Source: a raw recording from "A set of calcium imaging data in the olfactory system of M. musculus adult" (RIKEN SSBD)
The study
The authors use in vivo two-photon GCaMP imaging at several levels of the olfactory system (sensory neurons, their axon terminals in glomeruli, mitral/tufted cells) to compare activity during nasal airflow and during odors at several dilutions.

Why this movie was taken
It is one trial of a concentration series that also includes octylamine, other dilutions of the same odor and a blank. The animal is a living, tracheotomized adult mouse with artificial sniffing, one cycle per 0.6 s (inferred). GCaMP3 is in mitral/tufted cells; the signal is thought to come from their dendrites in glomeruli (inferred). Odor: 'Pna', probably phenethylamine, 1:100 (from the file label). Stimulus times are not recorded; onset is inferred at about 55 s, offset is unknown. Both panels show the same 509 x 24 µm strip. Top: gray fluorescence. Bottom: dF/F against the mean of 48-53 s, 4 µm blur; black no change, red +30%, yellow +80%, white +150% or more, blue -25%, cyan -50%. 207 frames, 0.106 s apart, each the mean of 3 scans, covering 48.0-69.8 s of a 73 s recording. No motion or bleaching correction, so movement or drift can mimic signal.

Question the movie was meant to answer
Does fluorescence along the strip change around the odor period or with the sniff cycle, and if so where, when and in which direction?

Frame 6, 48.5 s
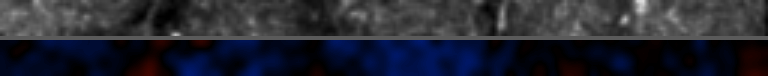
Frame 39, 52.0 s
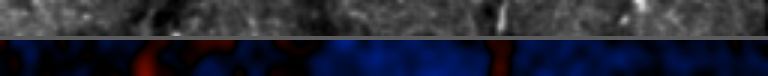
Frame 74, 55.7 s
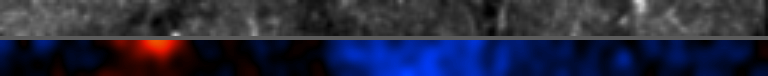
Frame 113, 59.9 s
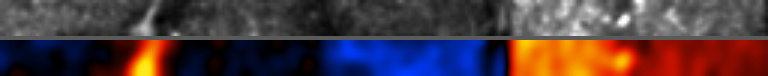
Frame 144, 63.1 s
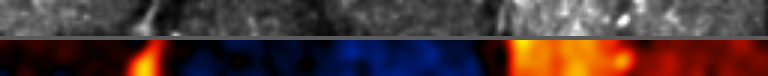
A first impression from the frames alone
Deep suppression with loss of sniff rhythm starts about 2.5 s before the neighbouring glomerulus is excited. Seen: from about 55.0 s one glomerulus-sized block falls to about 17% below baseline and loses its sniff pulses. The stretch across a sharp border is not excited until about 57.5-57.9 s. The notes report that the no-odor trial gives only a weaker dip with pulses kept, so losing the rhythm seems to need odor. Inference: the strong neighbour cannot have started the suppression. Either other glomeruli inhibit these tufts through periglomerular or short-axon cells, or odor reduces their own airflow-driven sensory input. Losing the pulses as well as the mean is expected if the input is lost.

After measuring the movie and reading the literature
Odor silences one glomerulus before its neighbour is excited
In 3 of 3 trials with one amine odor in one mouse, an odor-processing unit of the olfactory bulb dimmed and lost most of its sniff-by-sniff pulses two to six seconds before the unit beside it brightened, so that brightening cannot have started the dimming; a second odor dimmed it without this delay.

What causes the silencing is untested: there is no sensory-terminal or glutamate signal, drug block, valve record or repeat trial. What is seen is this. A glomerulus-sized block of mitral/tufted tufts that brightens at each artificial sniff goes dim and almost pulseless when Pna arrives. At 1:100 it starts to fall at 55.1-55.3 s and settles 17-18% below baseline; pulses shrink from 0.128 to 0.005-0.012 dF/F, with no overlap between 11 baseline and 7 suppressed cycles. The gray panel, decoded separately, keeps 5% of the pulse.

The stretch across the border rises only at 57.7-58.2 s, and is itself about 5% below baseline until then. In 3 of 3 Pna trials the block falls first, and the lag grows from 2.4-2.9 s at 1:100 to about 3-5 s at 1:300 and 5-6 s at 1:900. That neighbour's excitation therefore did not start the silencing. Slow odor build-up could explain the growing lag. Octylamine 1:900 breaks the order: the neighbour rises as the block falls, so the lead holds in 3 of 4 odor trials.

Several measurements qualify the first reading. The blank dips by about 9% and loses 29% of the pulse in the same window, so solvent, residual odor or a valve effect probably contributes; pulse loss is graded, not switched on by odor. Milder pulse loss also occurs elsewhere: the far-left stretch keeps 65-90% in the odor trials and another stretch 52-67% in three of four, while the far-right stretch keeps all of its pulse. Airflow continued, but a broader inhibition or a small flow change is possible. Other structures are active by 55.3-55.8 s, so lateral inhibition from them, or from glomeruli outside the strip, stays open at about 35%.

I prefer lost or shunted airflow-driven excitation (about 50%, inferred). Mean and rhythm fall together, and columns with larger pulses dip more after allowing for brightness in three of four odor trials, but not at Pna 1:900 or in the blank. Elsewhere, suppressed mitral/tufted calcium nearly always comes with suppressed glutamate input (PMC8059884).

Drift, detector floor, duplicate frames and three-scan averaging do not account for it. Suppressed and mixed mitral/tufted glomeruli are known (PMC11908152). Left as new is the near-total loss of airflow rhythm seconds before an adjacent glomerulus switches from suppression to excitation. The probable source paper could not be opened. One mouse, one strip, single trials: a new case of a known kind.

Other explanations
1. Lateral inhibition from other excited glomeruli (about 35%; not excluded). For: V rises at 55.3 s, B at 55.6-55.8 s, F at 56.7-56.9 s in the main movie; E also dips first; A and B pulses weaken in most odor trials; glomeruli outside the strip are unseen. Against: in Pna 1:300 and 1:900 B never rises and F is late, yet C is similarly deep; V leads or lags C too closely to order. The first reader allowed for this route.
2. Solvent, residual odor or valve change, as a contributor (about 60%), as the whole effect (<10%). For: the blank dip has the same timing (half-fall 55.3, half-recovery 61.5 s) and about half the depth. Against as sole cause: pulse kept 71% in the blank, 3-26% with odor. The blank excites E (+0.137), Pna suppresses it first (-0.049 to -0.061).
3. Reduced airflow as the whole cause (about 3%): A and B pulses do weaken, but F's are kept or grow and excited stretches pulse strongly.
4. Focus, drift or bleaching (<3%): sharp borders, small shifts, recurrence in 4 odor trials, abrupt reversal near 62 s in Pna 1:300 and 1:900.
5. Slow odor rise as the cause of E's dose-dependent delay (about 60%): leaves the order C before E intact, but makes the delay a delivery effect rather than a circuit one.

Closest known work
Nearest: PMC8059884 (opened, passages read): glutamate and calcium imaging of M/T tufts; odor suppresses M/T calcium below baseline, usually with reduced glutamate. Same kind of suppression. Left as new: near-total loss of an airflow rhythm seconds before an adjacent glomerulus turns from suppression to excitation, earlier at higher concentration.
PMC11908152 (opened, passages): M/T glomeruli in awake mice; suppression grows with concentration, some go from suppressed to excited across concentrations. Differs: amplitude against concentration, not order within a trial.
PMC6597857 (opened, passages): artificial inhalation; odor-evoked suppression uncommon, clean-air suppression exists. Differs: inhalation-triggered averages of cells.
PMC7335155 (opened, passages): antagonism in sensory neurons; inhibitory responses easier to detect in glomeruli. Differs: mixtures, sensory neurons.
PMC4801895 (opened, passages): optogenetic lateral inhibition, short-lived, up to 500 µm; bears on rival 1.
PMC13116878 (opened, passages): basal glomerular activity depends on airflow. No odor-evoked loss of rhythm in passages read.
PMC10904487 (opened, no matching passage). PMC5890244 (abstract in search only): excited and inhibited sister M/T cells.

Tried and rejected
Rejected as causes: lateral drift, detector floor, duplicate frames. Onset order was rechecked with three thresholds and thirds of E; order unchanged. Decoding artefact: gray panel gives the same pulse loss.
Display and averaging: each frame averages 3 scans (0.106 s), which cannot make a 2.4-6 s lag or selectively remove 0.6 s pulses from one block. The strip is a narrow view and the 48-69.8 s excerpt shows late recovery only partly. The 48-53 s baseline and unsubtracted offset make dF/F depths lower bounds of size, not true calcium changes; pre-odor windows stayed within -0.020 to +0.018 in C.
Claims narrowed: 'pulse loss needs odor' (blank loses 29%); 'suppression leads the neighbour' (fails in octylamine); 'pulses elsewhere unaffected' (A and B weaken in most odor trials); 'dip follows pulse size' (fails at Pna 1:900 and in the blank after allowing for brightness). Onset detection on cycle means also gave slow crossings in A (57.7 s at 1:300, 65.4 s at 1:900), so small late crossings are not trusted. One registration window failed in octylamine (47 px) because its pattern changed.

